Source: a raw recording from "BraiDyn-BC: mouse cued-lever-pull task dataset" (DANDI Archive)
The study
25 water-restricted, head-fixed mice were imaged over 15 training sessions while learning to pull a lever with the right forelimb within 1 s of a tone and hold it for water. The collection was made to relate cortex-wide activity to movement and to changes in behaviour during learning.

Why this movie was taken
It is one unselected excerpt of many, and may be uneventful. Awake female VG1-GC#99 (VGluT1-Cre::Ai162, 135 days old), training day 7. GCaMP6s in excitatory neurons reports population calcium, not single cells, through intact skull. Olfactory bulbs at top, visual cortex at bottom, left hemisphere on left. Left panel: blue-excited fluorescence, fixed contrast. Right panel: blue minus violet dF/F against each pixel's 25th percentile in this clip, -8.9% (black) to +26.7% (white); some blood-flow signal remains on vessels. Clip 0 to 59.4 s, 199 frames, about 0.3 s apart, each averaging 9 raw frames, so faster changes are blurred. Tones (0.2 s) with successful pulls: 3.9, 18.4, 24.7, 30.4, 35.9, 45.4, 57.5 s; water about 0.2 to 0.4 s later. Tones with too short a pull, no water: 14.0, 41.3, 53.3 s. Pulls and licks also occurred outside trials (about 10 and 49 s). Spatial scale not recorded.

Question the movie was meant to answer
Does activity across dorsal cortex change around tones, lever pulls, licking and water, and if so where and when?

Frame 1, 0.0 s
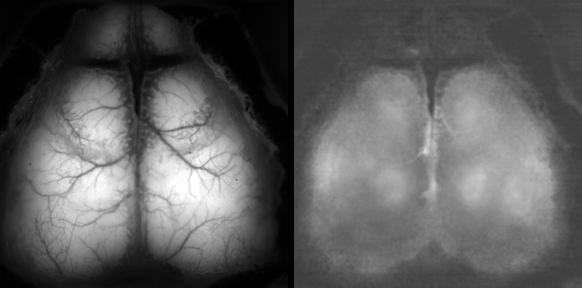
Excitatory cortical neurons across both hemispheres are being read out through intact skull. Their spiking admits calcium, which GCaMP6s reports with a decay of roughly a second, so each patch of signal pools somata, dendrites and axons of many cells. Frontal motor areas normally help plan and drive forelimb and tongue movements, somatosensory areas receive touch and proprioceptive feedback from limbs, face and whiskers, and visual and retrosplenial areas lie behind and along the midline. Callosal connections and shared arousal tend to keep the two sides in step. The experiment asks how a tone, a right-forelimb pull, licking and water engage these areas after a week of training.

No tone has yet sounded, but the cortex is not silent: most of it sits above its own low-activity baseline, by about 6 to 17%. The lever sensor registers a brief pull at 0.0 s and the tongue touches the spout at 0.1 s, so this bilateral pattern most simply belongs to an uncued pull-and-lick movement. Roughly mirror-image patches stand out in frontal cortex, in mid-posterior cortex beside the midline (probably hindlimb or trunk somatosensory) and laterally (probably face or whisker somatosensory), while more posterior, probably visual, cortex is weaker. The bright midline streak and its branches follow the sagittal sinus and draining veins, so they probably reflect residual blood signal rather than neurons.

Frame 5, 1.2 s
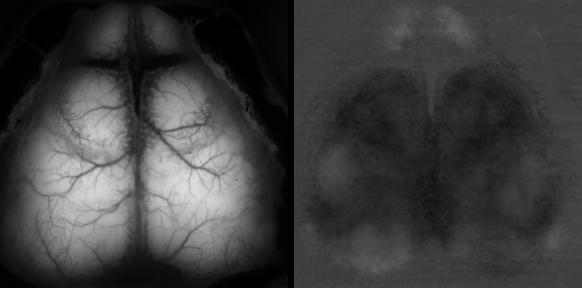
Excitatory populations across the cortex finish one brief burst, which accompanies the uncued pull and tongue contact logged at 0.0 to 0.1 s, and then fall quiet together, 2.7 s before the first tone. At 0.3 s calcium rises most in lateral, probably face or whisker, somatosensory cortex and at the posterior, probably visual, edge, while medial frontal cortex is already dimming. By 1.2 s most of both hemispheres has sunk below baseline, while lateral somatosensory and left posterior patches linger, suggesting that their neurons fired later or more strongly. No lever or tongue event follows in these seconds, so so wide a fall probably reflects shared withdrawal of excitation as the movement ends, with GCaMP6s clearance setting part of its pace; residual blood signal could deepen it.

The olfactory bulbs do the opposite, brightening on both sides from about 0.6 s, perhaps as mitral and tufted cells respond to sniffing, or as a slower signal trailing the movement. The midline streak vanishes by 0.6 s, which fits a blood or brain-motion signal.

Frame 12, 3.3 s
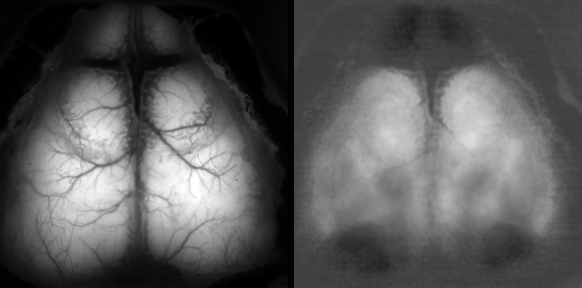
Excitatory cortex leaves its quiet phase in two separate steps, both before the 3.9 s tone, so neither answers the cue. At 1.5 s, anterolateral frontal neurons on both sides fire abruptly, with a smaller lateral somatosensory patch, stronger on the left. This frontal area is needed to plan and initiate licking in other mice [PMC10620095], but the spout records no tongue contact here, so any mouth movement was small or only intended. The signal is fading by 1.8 s, and by 2.1 s nearly all cortex is below baseline again, so the burst does not lead directly into what follows.

By 2.4 s medial frontal neurons are active while lateral cortex is low. Calcium then climbs through 3.3 s across frontal, sensorimotor and midline areas. The load sensor records very little body movement from 2 to 4 s, about a fifth of the session average, so rising arousal, small face movements or timed anticipation explain this rise better than sustained body movement.

The rise is not uniform: paired, probably hindlimb or trunk, somatosensory patches lag, which fits the still body, and probable visual cortex stays below baseline, perhaps through inhibition or reduced drive. The olfactory bulbs also darken, again opposing the cortex; residual blood signal could contribute.

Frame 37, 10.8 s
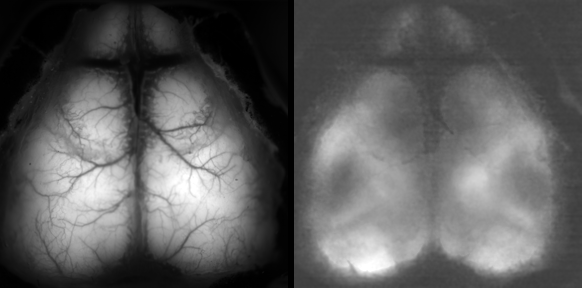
Cortical activity around the 3.9 s tone, pull and water moves from frontal toward sensory areas, and a second sensory wave follows without a tone. The frontal excitatory populations raised before the cue are already dimming by 4.5 s, while paired, probably hindlimb or trunk, somatosensory patches that had lagged become strong, and visual cortex recovers. By 5.7 s these patches and a band to lateral, probably mouth or forelimb, cortex dominate; lateral islands, probably whisker cortex, stay low. Feedback from pulling, bracing and licking could drive this, but tone, movement and reward overlap. The near symmetry argues against a purely right-forelimb signal. The midline flash, from 4.2 s, probably reflects blood or brain motion.

This wave eases at 6.0 s, then hindlimb or trunk, mouth and posterior, probably visual, cortex rise again to 7.2 s after brief uncued pulls at 6.4 and 6.7 s. No tongue contact is recorded after 5.1 s, so this second wave does not need licking at the spout; strong body movement from 6 to 8 s is the likelier driver. Frontal areas, near baseline throughout, drop below it by 7.5–7.8 s, and most cortex quiets by 8.4–9.0 s. Frontal cortex recovers from 9.0 s, before the pull and licks near 10 s, and a similar sensory pattern returns by 10.8 s without a tone.

The olfactory bulbs brighten from about 4.8 s and peak near 6.6 s, trailing the sensory rise and outlasting frontal activity.

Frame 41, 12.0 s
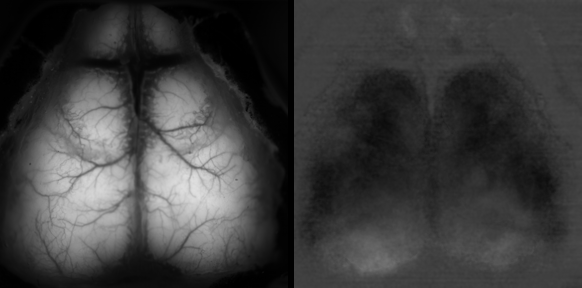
Excitatory cortex quiets from front to back after the untimed movements near 10 s, still 2 s before the next tone. Medial frontal cortex is below baseline by 11.1 s and anterolateral frontal cortex by 11.4 s. The lateral, probably whisker, islands follow by 11.7 s, and most of both hemispheres by 12.0 s. Probable visual cortex holds out longest, especially on the left, and the right, probably hindlimb or trunk, patch fades only gradually. Neurons there probably fired later or more strongly, with slow GCaMP6s clearance stretching the tail. The sensory cortex's steepest drop, from 10.8 to 11.1 s, looks fast for clearance alone, so a blood contribution is possible.

As at 1.2 s, a shared loss of drive as movement ends or arousal dips would fit, so this swing needs no cue or water. The olfactory bulbs, bright at 10.8–11.1 s, now dim alongside the cortex, so the opposition described earlier is not a consistent rule.

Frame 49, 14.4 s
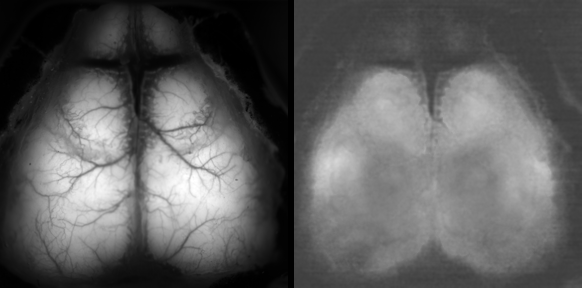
Excitatory populations in medial frontal and lateral, probably whisker, somatosensory cortex now lead two waves of activity, both beginning before the 14.0 s tone. Visual cortex falls below baseline by 12.3 s, completing the quiet phase. From 12.6 s, peaking at 12.9 s, the paired frontal patches and the lateral patches, strongest on the left, fire with a weaker midline, probably retrosplenial, rise, then fade by 13.5 s. In this same mouse under anaesthesia, moving the right whisker pad activates a matching left lateral patch and paired medial frontal patches, so a brief bout of whisking could explain this uncued burst. The body is otherwise quiet, with load about 0.3 of the session average and no pull or lick.

The same pattern is back at 13.8 s, at full strength in medial frontal cortex, while probable hindlimb or trunk areas stay low; it was therefore under way before the tone could have evoked it. By 14.4 s, with a short pull from 14.3 s, these areas and visual cortex have joined a near-global rise, strongest laterally between probable whisker and mouth cortex. The cue and pull probably add arousal and movement feedback. No water came, so reward delivery is not needed for this rise. Whisker cortex, low after the first trial, is active here, so recruitment differs between trials.

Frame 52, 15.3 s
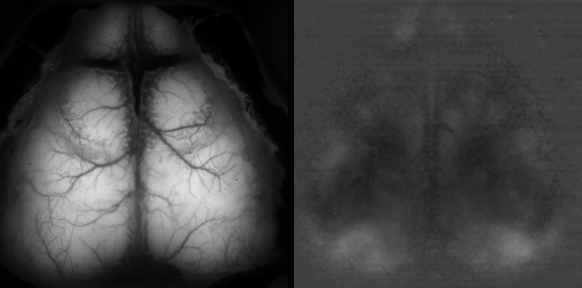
Excitatory activity moves outward after the 14.0 s tone and short pull, then collapses. By 14.7 s neurons in anterolateral frontal cortex and the adjoining lateral, probably mouth and forelimb, somatosensory cortex form a strong band on both sides, while medial frontal cortex is already dimming. Anterolateral frontal cortex is needed to plan and initiate licking in other mice [PMC10620095], yet the spout records no tongue contact in this trial. Pull feedback, jaw or face movement short of a lick, or preparation for one could drive the band; the near symmetry again argues against a purely right-forelimb signal. No water came, so receiving reward is not required. Hindlimb or trunk cortex rises only to about 9%, and the whisker islands never stand out as low, so the body-centred sensory pattern of the first trial does not develop.

The band is fading by 15.0 s, half a second after the pull ends, and by 15.3 s most frontal and sensorimotor cortex is below baseline, deepest in the paired central sensorimotor areas. This fall seems too fast for GCaMP6s clearance alone, so blood or motion signal may contribute. Meanwhile, paired posterior patches, probably visual cortex, dim by 15.0 s and then brighten slightly. This looks like fresh, late recruitment rather than a lingering tail, perhaps through changed arousal, gaze or inhibition.

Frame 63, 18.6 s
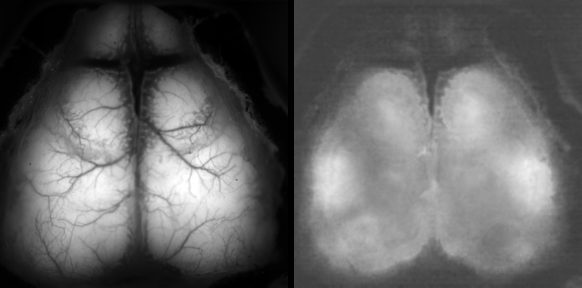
Medial frontal and lateral, probably whisker, excitatory populations re-engage together well before the 18.4 s tone and stay active for over two seconds. Both pairs are up by 15.9 s, while probable hindlimb or trunk cortex stays low and the late visual patches fade. By 16.8 s medial frontal activity peaks and midline, probably retrosplenial, cortex joins, with a thin arc behind whisker cortex that may mark higher visual or parietal areas. The body is nearly still from 16 to 18 s (load about 0.3 of average) and neither lever nor spout is touched, so sustained whisking with raised arousal could hold this state; waiting for the cue is possible but untested. Frontal calcium then eases while whisker cortex stays strong, so neurons there must keep firing to offset GCaMP6s clearance.

Between 18.0 and 18.6 s, hindlimb or trunk cortex fills in on both sides amid a near-global rise; only a right visual patch lags. As at 14.4 s, this fits cue-related arousal plus feedback from pulling and bracing, with the lever moving from 18.5 s. It is too early to reflect much water consumption. The sinus and its veins brighten only faintly here, so blood or brain motion explains little of this rise.

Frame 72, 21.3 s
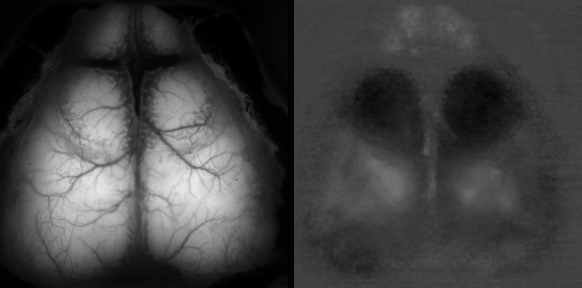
After the rewarded pull at 18.4 s, cortical activity passes from medial frontal and whisker areas to body and mouth somatosensory cortex. By 19.2 s, medial frontal neurons have dimmed while paired, probably hindlimb or trunk, patches and lateral, probably mouth or forelimb, cortex brighten. By 19.8–20.4 s these join as a band partly enclosing the whisker islands, which fall from strongest to near baseline on the left. Tongue contacts end at 19.1 s, whereas the lever stays pulled to 19.8 s and moves again at 20.1 s, so limb holding and posture probably sustain this band more than licking does; local inhibition could sharpen the contrast.

This repeats the first rewarded trial, whereas the unrewarded 14.0 s trial, a 0.2 s pull without tongue contact, collapsed within about 1.3 s without this late pattern. Because only held pulls earn water, reward, holding and drinking cannot be separated here, although the similar 10.8 s pattern favours movement over reward itself. At 20.7 s the left whisker island alone fires again, from about 5 to 14%, perhaps with right-sided whisker touch or movement. The olfactory bulbs brighten from 19.2 s and fade by 21.3 s, perhaps with sniffing or residual blood signal.

By 21.0–21.3 s frontal cortex sinks far below baseline, with a weaker drop in left visual cortex; the hindlimb or trunk patches fade last.

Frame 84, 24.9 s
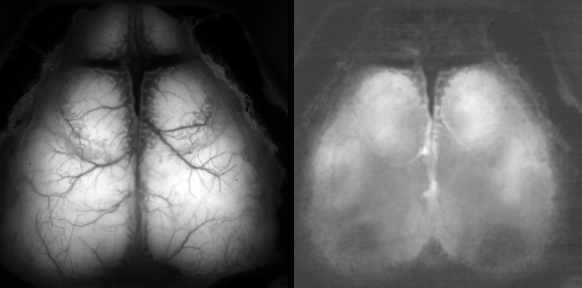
A trough of low excitatory activity moves across the cortex, then frontal and whisker populations switch back on, and just before the 24.7 s tone activity concentrates in anterolateral frontal cortex. Medial frontal neurons recover first, from 22.5 s, while the trough lies along anterolateral frontal and lateral, probably mouth and whisker, cortex. By 23.1–23.7 s it is deepest in paired, probably visual, areas. Loss of drive, local inhibition or slow blood signal could stagger these lows.

At 23.4 s frontal cortex and the lateral, probably whisker, patches fire together while hindlimb or trunk cortex stays low, much as before 14.0 and 18.4 s. The body is quiet then, with no pull or lick, which fits whisking and arousal as well as waiting for the cue. By 24.3–24.6 s the whisker patches halve while anterolateral frontal cortex climbs to about 21%. Preparation for a lick or pull is plausible, since this area is needed to plan and initiate licking in other mice [PMC10620095].

At 24.9 s, just after the tone and as pulling and licking start, nearly all cortex jumps, with visual patches lagging; cue arousal and movement feedback are plausible, drinking too early. Sharp vessel edges and another midline flash suggest that brain motion or blood inflates this step.

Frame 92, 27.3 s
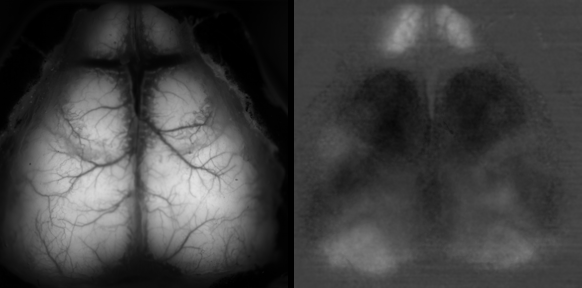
Excitatory activity again passes from frontal to body and mouth somatosensory cortex after the rewarded pull, then collapses. By 25.2 s visual cortex has caught up in a nearly uniform rise, while medial frontal neurons are already dimming. By 25.8–26.1 s lateral, probably mouth, cortex, brighter on the left, and paired hindlimb or trunk patches dominate. By 26.4 s they form a band around the quieter whisker islands. This third rewarded repeat fits sensory feedback from holding the lever (to 26.3 s), licking (to 25.9 s) and bracing, with less whisking, though reward itself is not separable.

Between 26.4 and 27.0 s, just after the lever is released, most cortex drops sharply, and frontal areas go deepest below baseline by 27.3 s. Lost drive as movement ends is therefore plausible, but the speed suggests a blood or motion contribution. Paired visual patches outlast this collapse and rise again by only 1 to 2%, a weaker form of the late recruitment after the unrewarded 14.0 s trial, which shows that it does not require water. The olfactory bulbs, bright from 25.8 s, stay bright through the collapse; sniffing or residual blood signal could explain this.

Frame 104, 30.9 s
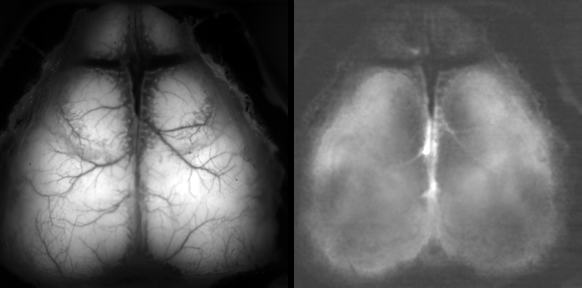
Excitatory cortex goes through its deepest trough yet, makes a brief uncued burst, and then rises almost globally after the 30.4 s tone. By 27.9 s frontal and lateral sensorimotor areas are far below baseline, while the late visual activity is fading. A shared loss of drive is plausible, but blood signal could deepen this low. Medial frontal neurons recover first, at 28.5 s, and by 29.1 s they and the lateral, probably whisker, patches are active together while the body is still.

This time the frontal–whisker state does not hold until the cue. The whisker patches fade, the left more, and activity shifts toward anterolateral frontal cortex by 29.4–29.7 s, and all of it is weak by 30.3 s. That favours a short whisking or arousal bout over steady waiting. Hindlimb or trunk patches, stronger on the right, emerge faintly around the tone, perhaps with postural bracing.

By 30.9 s anterolateral frontal and lateral, probably mouth or forelimb, cortex lead on both sides, while medial frontal cortex joins only weakly, reaching about 6 to 7%. Cue arousal, pull feedback and early licking overlap here. The bright midline and vessels suggest that blood or brain motion inflates the jump.

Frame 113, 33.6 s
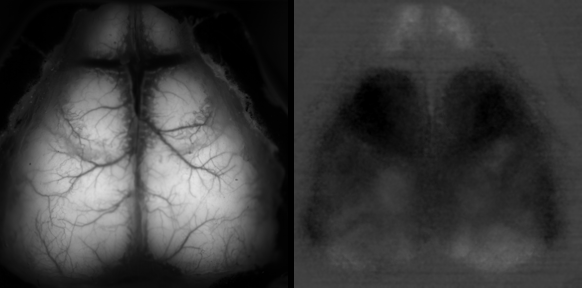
Excitatory activity again passes from frontal and mouth areas to body somatosensory cortex after the rewarded pull at 30.4 s, then collapses. At 31.2 s anterolateral frontal and lateral, probably mouth or forelimb, cortex are near their peak on both sides. Medial frontal cortex stays weak and then falls, perhaps because its neurons had already fired before the cue or are locally inhibited.

By 31.8 s paired, probably hindlimb or trunk, patches and posterior visual cortex are strong, and a band surrounds the quiet whisker islands. This fourth rewarded repeat again fits pulling, licking and bracing with little whisking. Lever and tongue contacts end at 31.5–31.7 s. Frontal cortex is near or below baseline by 32.4 s, while the band weakens more slowly and remains visible to 33.0 s, which suggests some continuing posture or body movement beyond the pull.

Between 33.0 and 33.6 s the rest collapses, more than a second after the pull and licks ended, with a possible blood contribution. Visual cortex only fades more slowly this time, without the earlier late rebound. The olfactory bulbs, bright from 31.8 s, now dim too.

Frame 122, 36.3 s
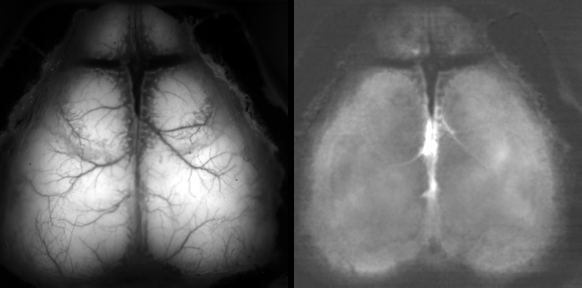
Medial frontal excitatory neurons again lead the recovery, about 1.7 s before the 35.9 s tone. They are up by 34.2 s, while lateral frontal and sensorimotor cortex is still deeply low, then stay active through 35.4 s. Only the right, probably whisker, patch joins clearly; the left is faint, though it was often the stronger side earlier, so uneven whisker movement or touch is possible. Hindlimb or trunk cortex sinks again after a partial recovery at 34.5 s, perhaps through reduced body feedback or local inhibition. Unlike before the 30.4 s tone, frontal activity lasts almost to the cue, so waiting remains possible alongside arousal.

By 36.0 s nearly all cortex has jumped, frontal and lateral areas most. By 36.3 s hindlimb or trunk and visual areas have largely caught up, consistent with cue arousal and movement feedback. A right lateral, probably mouth or forelimb, focus is brightest, which a contralateral right-forelimb signal alone would not predict. The strong sinus and vein flash means blood or brain motion may inflate this step.

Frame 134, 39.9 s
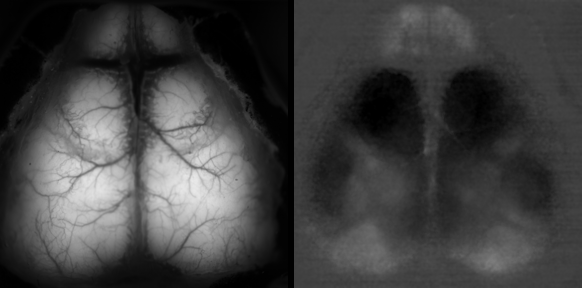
After the rewarded pull at 35.9 s, excitatory activity passes from frontal to mouth and body somatosensory cortex for the fifth time, and here the sensory phase is long and renewed part-way. At 36.9 s anterolateral frontal and lateral, probably mouth or forelimb, neurons are strongly active on both sides while medial frontal cortex dims. By 37.5 s a band joins lateral cortex, the hindlimb or trunk patches and an arc behind the quiet whisker islands, brighter on the right, again not what a right-forelimb signal alone predicts. Hindlimb or trunk and visual cortex ease at 37.8 s, then rise again to 38.4–38.7 s, so neurons there must fire anew. Tongue contacts ended at 37.0 s, but the lever moves once more at 37.8 s and body movement is the highest of the clip from 36 to 38 s, so limb and body movement explain the long phase better than extended licking.

By 39.3 s frontal cortex is below baseline and the band fades, the hindlimb or trunk patches last; by 39.9 s frontal areas are deeply low and whisker areas more modestly so. Visual cortex outlasts them without a clear rebound. The olfactory bulbs are bright from 37.5 to 39.3 s and fade with the band, which fits sniffing during and after the movement, though blood signal remains possible.

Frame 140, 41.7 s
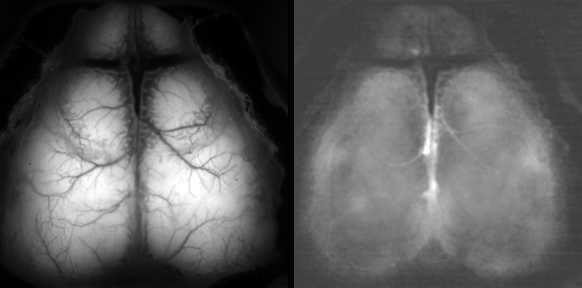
Excitatory frontal cortex leaves its trough in two brief, spatially distinct bursts around the approach of the 41.3 s tone, then nearly all cortex rises. Visual cortex rebounds modestly, from about 4 to 8%, at 40.2 s while frontal cortex is still low. At 40.5 s, medial frontal and lateral, probably whisker, populations fire together, more strongly on the right, consistent with a short whisking bout. This fades by 40.8 s, too abruptly for GCaMP6s clearance alone.

By 41.1 s, anterolateral frontal neurons on both sides are strongly active while posterior cortex stays low, as at 1.5 s. Preparation for licking, or an early mouth or forelimb movement, is plausible, since pull and tongue contact begin at 41.5 s; frame averaging leaves the order relative to the tone uncertain. That focus weakens by 41.4 s as activity spreads to midline, probably retrosplenial, cortex, then nearly everywhere by 41.7 s, with visual cortex lagging. Cue arousal, the short pull and licking could drive this rise; the sinus flash suggests blood or motion inflates it.

The olfactory bulbs keep a weak signal until 40.5 s, well after the sensory band has gone.

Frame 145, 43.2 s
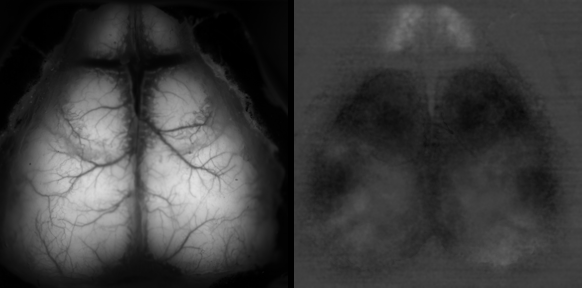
Excitatory activity after the 41.3 s tone and short pull runs through the frontal-to-sensory sequence of the rewarded trials, but without water and more briefly. At 42.0 s lateral, probably mouth or forelimb, neurons are strongest on both sides while medial frontal cortex already lags. By 42.3 s probable hindlimb or trunk cortex, an arc behind the quiet whisker islands (brightest on the left) and right posterior visual cortex are active. The lever moves only momentarily at 41.5 s, but the tongue touches the spout from 41.5 to 42.0 s, so licking for expected water, with pull and postural feedback, could drive this. The short 14.0 s pull, which had no tongue contact, lacked this body pattern. Neither drinking nor a sustained hold is therefore needed for it; water may instead prolong licking and movement and so the sensory phase.

The midline flash is gone by 42.3 s while cortex stays bright, so that artefact alone cannot explain the rise. Activity then falls, frontal cortex first, and by 43.2 s frontal and whisker areas are deeply low while posterior sensory and visual cortex lingers near baseline. This probably reflects lost drive, perhaps deepened by blood signal. The olfactory bulbs stay bright from 42.3 s, so drinking is not required for that either.

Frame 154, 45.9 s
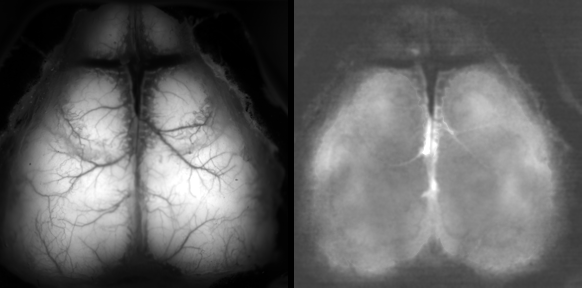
Excitatory cortex makes one brief uncued rise that outlasts itself in one hemisphere, then frontal neurons lead the response around the 45.4 s tone. At 43.8 s the trough is deepest in anterolateral frontal and lateral, probably mouth and whisker, cortex. By 44.1 s a modest, symmetric rise covers most areas, including probable hindlimb or trunk cortex, but spares the whisker islands. At 44.4–44.7 s the right hemisphere falls while the left stays about 3% higher on average, most clearly in left lateral and posterior cortex; this is the clip's largest left–right split. No pull or lick is recorded, so a one-sided posture shift or face movement is possible, and shared arousal alone would not predict it.

By 44.7–45.0 s paired anterolateral frontal patches are active while hindlimb or trunk and visual areas sink low. Lateral whisker cortex stays weak, so whisking does not readily explain this frontal onset; waiting or preparation to lick or pull might.

At 45.6 s, as the pull and licks begin, medial frontal, midline, probably retrosplenial, and lateral cortex have joined, with hindlimb or trunk patches still low. By 45.9 s these largely catch up and lateral, probably mouth or forelimb, cortex leads, fitting cue arousal and pull feedback. The broad retrosplenial rise precedes the strongest sinus flash, so vessel artefact alone is unlikely, though it may inflate the last step.

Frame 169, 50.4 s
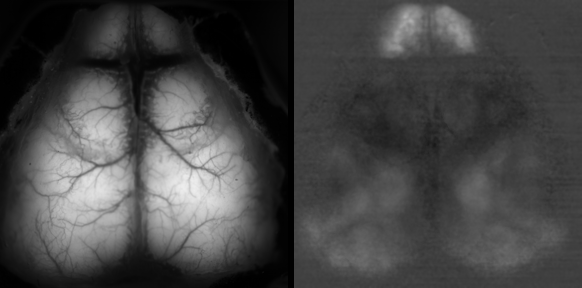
Excitatory activity completes the sixth rewarded frontal-to-sensory sequence, then an uncued pull and licks at 49.1–49.4 s evoke a very similar sensory phase. At 46.8 s paired, probably hindlimb or trunk, patches and the band around quieter whisker islands are strong while medial frontal cortex is dim. From 47.4 s medial frontal patches return, and by 48.0 s a focal area behind whisker cortex, strongest on the left, is brightest, while anterolateral frontal neurons have sunk a few percent below baseline. Possibly parietal or higher visual, this focus may be driven by gaze or whisker input.

By 48.6 s all but this focus and visual cortex is near or below baseline. At 49.2 s nearly all cortex rises at once, with medial frontal, hindlimb or trunk and a left lateral focus high. The midline flash is faint at 48.9 s and strongest at 49.5 s, so it grows with the cortical rise just after the pull begins, as in cued pulls; it belongs to movement rather than to the tone and may inflate the rise. It is gone by 49.8 s while the body and mouth band remains, without tone or fresh water, favouring pulling, licking and posture as drivers. By 50.4 s nearly all cortex has collapsed, frontal areas deepest, while body and visual patches linger. The olfactory bulbs stay bright despite a dip at 48.6–48.9 s, perhaps with sniffing or blood signal.

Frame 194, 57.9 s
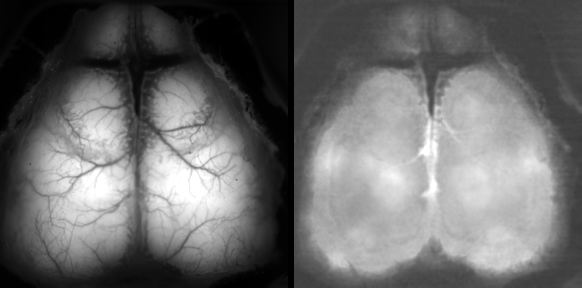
Excitatory cortex passes from a deep frontal and lateral trough through a short unrewarded response, then a very strong uncued frontal burst, before rebuilding the frontal-whisker state ahead of the final cue. After the frontal and lateral low at 51.0 s, the whisker islands are the deepest areas at 51.6 s, suggesting lost sensory drive or local inhibition. By 52.5 s frontal and anterior lateral cortex recover ahead of the 53.3 s tone, while visual cortex is low.

At 53.7 s, just after the short pull, lateral, probably mouth or forelimb, neurons reach about 17% and hindlimb or trunk cortex 13%, but by 54.0 s most of this has gone. With no tongue contact, the later body band around quiet whisker islands does not form, as after the 14.0 s pull.

At 54.9 s anterolateral frontal neurons fire at about 25%, their strongest in the clip so far, with a lateral strip, over low hindlimb or trunk cortex; they are still raised at 55.5 s. Neither lever nor spout is touched, so unexecuted licking preparation or a face movement is possible. By 56.7 s, activity has moved to medial frontal and whisker populations with the body still, fitting whisking or waiting.

At 57.9 s, just after the tone and as pull and licks begin, nearly all cortex is high. Hindlimb or trunk cortex is strong on both sides, slightly more on the left, fitting bracing with possible right-body feedback; the sinus flash suggests that blood or motion inflates the rise.

